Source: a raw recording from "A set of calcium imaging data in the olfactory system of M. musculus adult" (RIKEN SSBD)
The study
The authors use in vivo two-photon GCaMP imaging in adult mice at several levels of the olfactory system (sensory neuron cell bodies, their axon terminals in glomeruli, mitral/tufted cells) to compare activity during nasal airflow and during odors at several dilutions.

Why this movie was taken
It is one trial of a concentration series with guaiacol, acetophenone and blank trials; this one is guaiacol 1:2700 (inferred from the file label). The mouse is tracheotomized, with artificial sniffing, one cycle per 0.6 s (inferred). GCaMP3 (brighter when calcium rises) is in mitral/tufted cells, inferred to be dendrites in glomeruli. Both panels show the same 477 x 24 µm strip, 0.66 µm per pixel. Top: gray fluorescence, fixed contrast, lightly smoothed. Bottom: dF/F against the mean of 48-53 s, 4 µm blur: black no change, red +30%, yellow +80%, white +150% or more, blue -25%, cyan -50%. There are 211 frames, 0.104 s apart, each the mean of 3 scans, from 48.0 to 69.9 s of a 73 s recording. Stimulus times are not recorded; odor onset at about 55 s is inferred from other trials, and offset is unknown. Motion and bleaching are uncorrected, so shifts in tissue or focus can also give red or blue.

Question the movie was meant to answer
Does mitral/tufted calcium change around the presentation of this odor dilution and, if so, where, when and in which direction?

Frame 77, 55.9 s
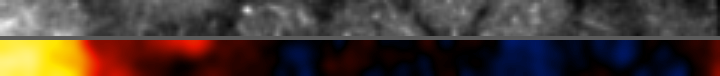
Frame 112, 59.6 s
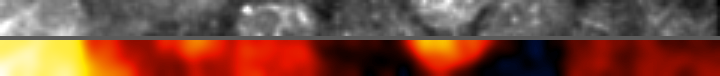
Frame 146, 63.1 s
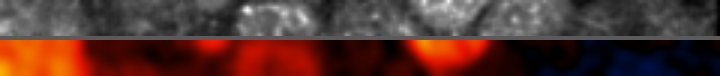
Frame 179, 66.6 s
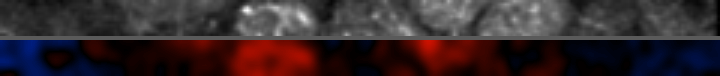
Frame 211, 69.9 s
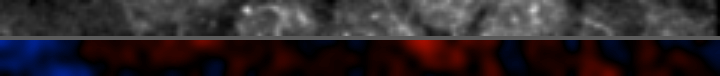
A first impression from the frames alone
The cup-shaped glomerulus moves to a later sniff phase as odor ends, alternating with the bright-rimmed glomerulus. Seen: late in the trial the two swap within 0.2 s: at 66.6 s the bright-rimmed glomerulus is at about 20% while the cup is low, and at 66.8 s the bright-rimmed one has fallen back while the cup is near 30%. Earlier notes measured the cup cresting about 0.2 s after the first responder during odor, then roughly 0.25 s later still, and report the same at 1:8100. Established: mitral and tufted cells can fire at different sniff phases, and stronger drive usually advances phase. Inference: the shift could be simple phase delay with weakening drive, or a change of source (odor-locked input lost, a later airflow- or exhalation-locked input left). Opposite phase in near neighbours also argues against common tissue movement.

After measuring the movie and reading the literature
One glomerulus changes sniff timing after odor ends
In one mouse, a single patch of the brain's smell circuit that stayed active after an odor ended (3 of 3 such trials) went on pulsing with each artificial sniff but at a clearly different moment, about a third to half a cycle away from its neighbours.

The cause could not be tested: there is no airflow trace, no sensory-terminal recording and no block of inhibition. What follows separates what is seen from what is guessed.

Glomeruli in this strip pulse with each 0.6 s artificial sniff even without odor. The reader saw the cup-shaped one move to another sniff phase as guaiacol 1:2700 ends. It is there. Measured against other glomeruli, the cup crests at +0.11 s during odor and -0.22 s (or +0.38 s) afterwards, while its neighbours keep or return to their resting phases. The swap is real: the bright-rimmed glomerulus peaks at 66.46 s, the cup at 66.77 s.

The cup stays elevated after odor in 3 of 5 trials, two odors, and changes phase in 3 of 3; it does not in the blank or after acetophenone 1:2700, where it falls to near baseline. Of 21 post-odor cycles 16 lie more than 0.15 s from the resting phase, only 3 of 7 in this movie. Relative to the far glomeruli the post-odor crest is 0.36-0.42 s later, modulo 0.6: close to opposite for acetophenone, less so for guaiacol. In guaiacol single cycles suggest a later move; in acetophenone the direction is unresolved. All this is apparently one mouse and one strip.

Averaging three scans did not make it: a rhythm injected at +0.11 s came back at 0.100-0.114 s. Nor did motion, detrending or choice of pixels. The strip is an excerpt, so unseen neighbours may matter.

Drive strength alone does not explain it: at matched level 3 rise cycles lie at +0.06 to +0.10 s and 14 of 14 fall cycles at -0.13 to -0.29 s.

The most likely cause is a lasting drive cut back once per sniff, by neighbours or by clean air washing out residual odor. Acetophenone 1:100 fits well, with a dip of 18-21% of the falling level. Guaiacol fits less well: the dip does not scale with level and lags the first responder's crest. Elevated neighbours do not shift (first responder 0 of 2, bright-rimmed 0 of 2). I first thought a leftover airflow rhythm of the cup was excluded, because no positive mix of its resting and odor rhythms fits. But in the blank, subtracting surround light reverses the cup's weak resting phase, so a masked airflow rhythm, the reader's change of source, remains possible.

The nearest work opened describes phase shifts during odor (PMC2258318) and OFF activity without sniff phase in the passages read (PMC13066794). The post-odor phase was not found, but the likely source paper could not be read.

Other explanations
Hidden airflow rhythm of the cup, already at the late phase at rest but masked by surround light, then unmasked or amplified by after-drive (the reader's 'change of source'): supported by the blank after surround subtraction (-0.20, -0.27 s), but subtracting a surround that is more modulated than the cup produces such a reversal by arithmetic. About 0.2.
Simple delay with weaker drive: crest is later at weaker odor drive (Acp 1:100 -0.07, Acp 1:2700 -0.01, Gua 1:2700 +0.11, Gua 1:8100 +0.13 s). Against as the whole story: 3 rise versus 14 fall cycles at matched level. But dendritic calcium level may not equal input drive. About 0.1.
Odor on reversed or exhaled flow reaching some receptors only: airflow protocol unknown. About 0.08.
Shift from tufted- to mitral-dominated signal: these lock to different sniff phases. About 0.08.
Processing or motion artefact: a rhythm injected at +0.11 s on each trial's cup trend with 3-scan averaging is recovered at 0.100-0.114 s (sd 0.010-0.012); sniff-locked image shift at most 0.019 um outside odor. About 0.04.

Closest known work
Nearest opened: PMC2258318 (passages): rat mitral/tufted firing bands shift along respiration phase with odor mixture, modelled as summed air and odor inputs. Same: odor-dependent phase. Differs: compares air before odor with odor; no post-odor phase in the passages found. Left as new: the post-odor phase of a persistently active glomerulus.
PMC13066794 (passages): mitral/tufted glomeruli show OFF activity for seconds, anticorrelated with ON activity. Same: post-odor persistence. Differs: no sniff-phase result in the passages found.
PMC7378796 (passages): different sniff phases of mitral and tufted cells, odor-evoked phase shift in putative mitral cells; no post-odor phase found.
PMC8059884 (passages): glutamate onto mitral/tufted dendrites, with slow return after odor in some cases; no post-odor phase found.
PMC4672005 (passages): latency with concentration and adaptation, during odor.
PMC9145232 (passages): inhalation- and exhalation-coupled units; no post-odor phase found.
PMC6397952 (passages): concentration decrements between sniffs.
PMC3610170 (passages): apparent offset responses from sniff bursts.
PMC3432043 (opened, no match). PMC5179112 (abstract only): respiratory excitation then inhibition without odor.

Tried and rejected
Motion, clock drift, trend leakage, ROI choice and 3-scan averaging as causes of the post-odor phase. A general rule that elevated glomeruli shift: rejected, FR 0/2 and BR 0/2 in guaiacol; BR rising late in Acp 1:2700 stays at -0.06 to -0.15 s. Second patch (x 204-224): shifted on average in 3 trials, but coherent only in Gua 1:8100 (R 0.67, 7/7 cycles) and Acp 1:100 (R 0.83, 4/7); weak in Gua 1:2700 (R 0.22, 3/7); and 4/7 cycles also exceed 0.15 s in Acp 1:2700, where the mean shift is 0.10 s. A flat-looking neighbour (x 335-395) also has a shifted post-odor phase in Acp 1:100 but at amplitude 0.004, too weak to use. Multiplicative gating: holds in 1 of 3 trials. Exact antiphase: not supported in guaiacol. Superposition test: weakened by the blank result. Acp 1:100 has no matched rise cycles, so that test rests on guaiacol only. Gua 1:2700 post-odor phase is the least regular (cycle R 0.68). Unbinned scans were not available.

